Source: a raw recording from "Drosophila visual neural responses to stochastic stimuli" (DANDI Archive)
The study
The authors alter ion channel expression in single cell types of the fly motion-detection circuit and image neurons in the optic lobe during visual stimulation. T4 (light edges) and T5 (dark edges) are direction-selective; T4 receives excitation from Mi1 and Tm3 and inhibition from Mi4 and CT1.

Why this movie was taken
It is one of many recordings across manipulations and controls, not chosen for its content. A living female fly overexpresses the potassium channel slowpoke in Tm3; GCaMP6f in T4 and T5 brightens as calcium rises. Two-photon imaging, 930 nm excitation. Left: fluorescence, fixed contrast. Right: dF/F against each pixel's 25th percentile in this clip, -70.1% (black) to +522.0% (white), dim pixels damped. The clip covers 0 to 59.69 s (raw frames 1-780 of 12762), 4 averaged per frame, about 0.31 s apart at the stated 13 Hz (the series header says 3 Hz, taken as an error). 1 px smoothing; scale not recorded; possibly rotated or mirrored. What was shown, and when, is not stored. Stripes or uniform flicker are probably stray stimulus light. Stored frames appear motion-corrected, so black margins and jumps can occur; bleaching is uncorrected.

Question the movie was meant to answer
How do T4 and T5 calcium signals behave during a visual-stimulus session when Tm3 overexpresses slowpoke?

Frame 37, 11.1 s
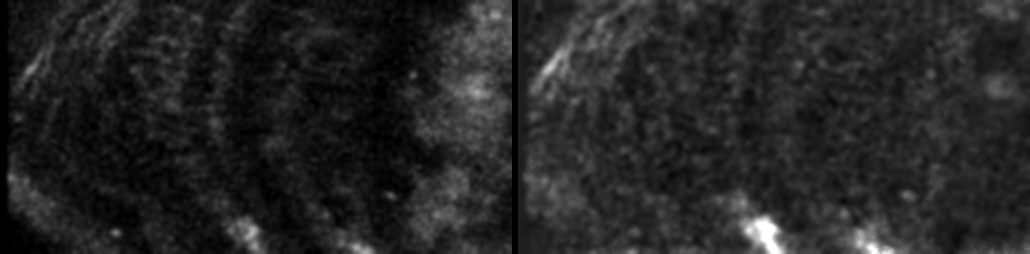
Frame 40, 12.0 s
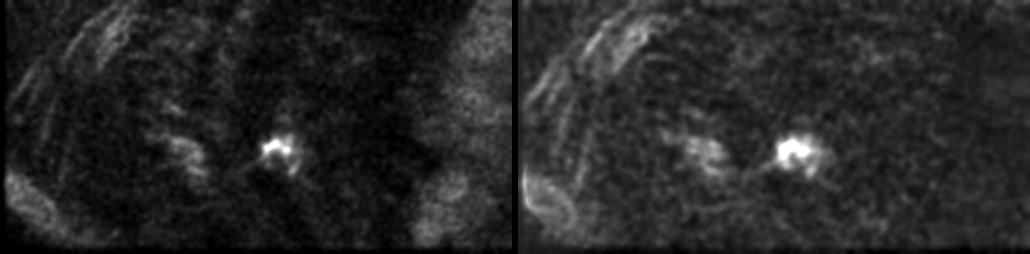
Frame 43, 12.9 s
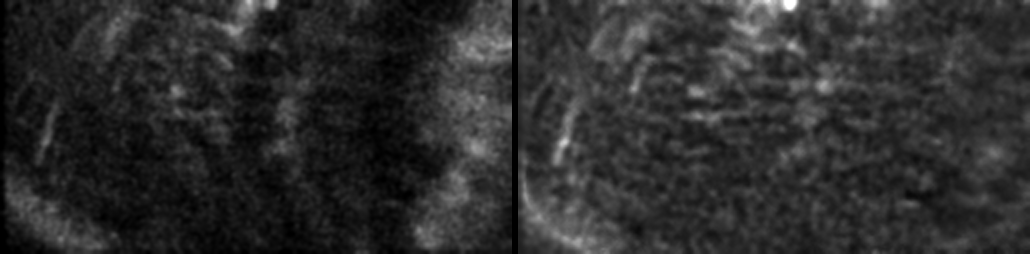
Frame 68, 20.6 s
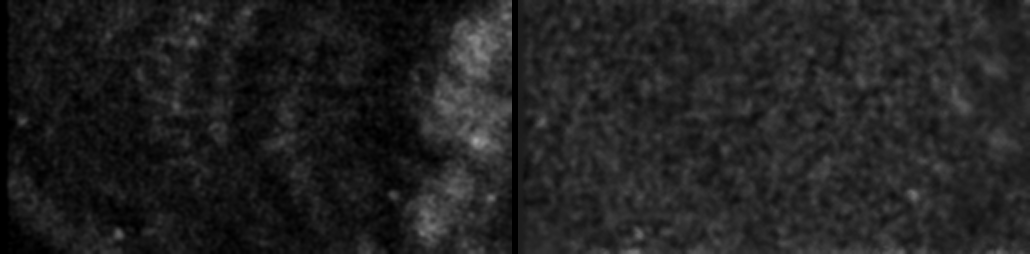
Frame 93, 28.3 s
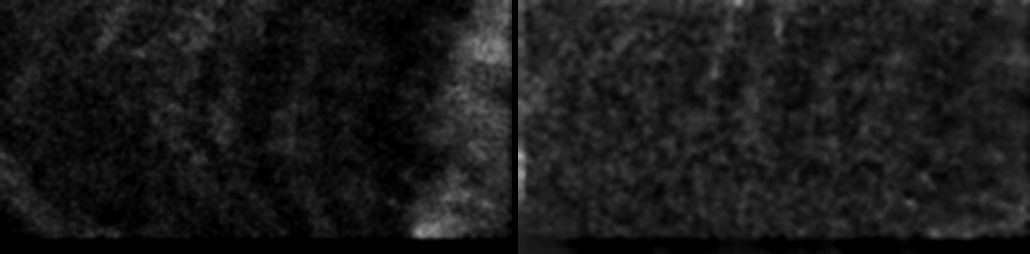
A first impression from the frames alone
Alternate waves recruit two different fibre sets, which might separate T4 from T5 in this mixed recording. Seen: in the episodes at 11-13, 32-35 and 59-60 s the corner fibres and curved strip brighten, and the third-band response at 12.0, 34.8 and 59.7 s is compact. In the waves at 23-26 and 47 s the strip stays dim, the corner fibres are weak, a straight fibre with the opposite slant lights up instead (25.5-27 and 47.1-47.4 s), and the third-band response is beaded or spread along the band. The alternation cuts across direction: 12 and 24 s run one way, 35 and 47 s the other. Known: T4 axons come from the medulla and T5 axons from the lobula, and the two answer light and dark edges. Inference: the stimulus may alternate contrast polarity about every 12 s, so that one fibre set and the strip belong to one type and the straight fibre to the other. If so, the effect of slowpoke in Tm3 could be read from the T4 epochs with the T5 epochs as an internal control. Caveats: only five waves, corner fibres also show near 50-51 s during movement, and focus shifts change which fibres are in plane.

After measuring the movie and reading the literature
Light and dark edges light different fly fibres
In one fly's motion-vision centre, a strip of nerve branches responded in both periods when the screen seems to brighten and in neither when it seems to darken, while one slanting fibre did mainly the reverse, as the known light-edge (T4) and dark-edge (T5) cells would.

T4 and T5 share targets in the lobula plate but collect input in different places: T4 in the deepest medulla layer, for light edges, T5 in the first lobula layer, for dark edges. The first reader proposed that two fibre sets in this clip are those two populations. The decisive tests, a stimulus file and separate T4 and T5 drivers, are not available, so cell identity stays inferred.

In this one fly the strip at lower left responds in 2 of 2 epochs of one kind (391 and 424 units) and in 0 of 2 of the other (6 and 15). A fibre leading toward it behaves alike. A fibre of opposite slant prefers the other epochs (332 and 188, against 90 and 82). But the corner bundle is active in 4 of 4 epochs, and the compact or beaded shape of the third band does not alternate. The last wave repeats the first after 48 s, so there are four conditions, not five.

Because regions were drawn after watching the movie, I also tested every active pixel: preference in the first two epochs predicted preference in the next two, with the sweep reversed (r 0.75, 2,873 pixels; shifted-map limit 0.21). Only 30 pixels were strongly dark-preferring, perhaps one fibre.

The darkest pixels brighten in strip epochs and dim in the others, here and in 5 of 5 other movies. The change is nearly additive and outlasts the calcium waves, as stray screen light would. I infer light edges, then dark edges, so the strip is probably T4. At 11-14 s activity climbs the lobula plate while it descends the strip, fitting the known inversion between medulla and lobula, but this is clear in only 1 of 2 light epochs.

Could processing have made this? Averaging four frames blurs time but cannot silence the strip selectively. Stray light does inflate the change panel, and was subtracted. Focus was matched in one pair of epochs. The excerpt is the larger limit: 780 of 12,762 raw frames, one complete cycle.

Other flies temper the claim. The clean strip pattern appears in 0 of 3 testable movies; held-out preference in left fibres exceeds the null in 2 of 3, and lobula-plate preference does not carry over in one fly. The no-target control is among the two, so nothing requires slowpoke.

The nearest opened paper, PMC13211874, already sorts mixed T4/T5 recordings by ON and OFF edges. What remains new is only that chiasm fibres and a strip show the split in this clip. The source paper could not be opened.

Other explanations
1. Focus or z shift selects fibres. For: focus index varies 0.57-0.92. Against: one focus-matched light/dark pair differs fully in the strip, and preference holds in held-out epochs. Likelihood 0.05 for the strip, 0.25 for differences within the corner.
2. Direction, not polarity. Against: the strip answers 2 of 2 sweep directions in light epochs and 0 of 2 in dark; pixel preference carries across directions, r 0.75. Likelihood 0.03. In other flies direction may matter more: rec_15983202's fibres fired strongly in 1 of 2 light epochs, and lobula-plate preference in rec_15983053 did not carry over (r -0.03).
3. Background is out-of-focus calcium. For: it rises alongside responses and is not perfectly flat. Against: dimmest pixels show it most, it outlasts waves, same in 5 of 5 other flies. Likelihood 0.07.
4. Strip is lobula layer 1 (T5). For: no landmark; inversion in only 1 of 2 epochs. Against: strip epochs brighten. Likelihood 0.15.
5. Split caused by slowpoke in Tm3. Nothing requires it; held-out preference also exceeds the null in the no-target control, r 0.44. Likelihood 0.03.

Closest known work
Nearest: PMC13211874 (opened; eLife 2026). T4/T5 recordings always start with ON and OFF edges in four directions, and pixels are sorted into T4 or T5 by contrast preference and lobula-plate layer. Same: reading T4 and T5 apart in a mixed recording. Differs: axon terminals, C2/C3 block. Left as new: only that strip and chiasm fibres show the split in this unpublished clip.
PMC5582866 (opened; eLife 2017): T4 dendrites in proximal medulla, ON; T5 dendrites in innermost lobula, OFF. Differs: no fibre tracts.
PMC6797552 (opened; EM of second optic chiasm): T4 fibres in bundles to M10, T5 fibres in sheets to Lo1, with medulla-lobula inversion. Differs: no activity.
PMC5737883 (opened; PLoS One 2017): calcium imaging in T4 and T5 dendrites. Differs: reverse-phi stimuli.
PMC8371135 (opened): ON and OFF inputs to T5. Differs: input neurons.

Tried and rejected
- Two clean sets including the corner bundle: rejected, active in 4 of 4 epochs.
- Compact versus beaded third band as a marker: rejected.
- Five independent waves: rejected, 48-s repeat.
- Values without background removal: rejected, stray light lifts dim fibres.
- Focus as cause of the strip split: rejected on one matched pair.
- Strip in other flies: rec_15983202 at most 27 units, no clear peak; rec_15982218 +162 at 12.8 s (neighbour sd 20), then 59, 56 and 25 in the next dark, light and dark epochs. rec_15983053 lower-left fibres: 457, 83, 72, 216, so they follow neither polarity cleanly.
- Held-out preference in lobula plate: main r 0.40, rec_15983202 0.33, rec_15982218 0.41, rec_15983053 -0.03.
- Left region of rec_15983202: only 27% of 44 light-preferring pixels stayed so (base rate 4%).
- Inversion in second light epoch: not clear.

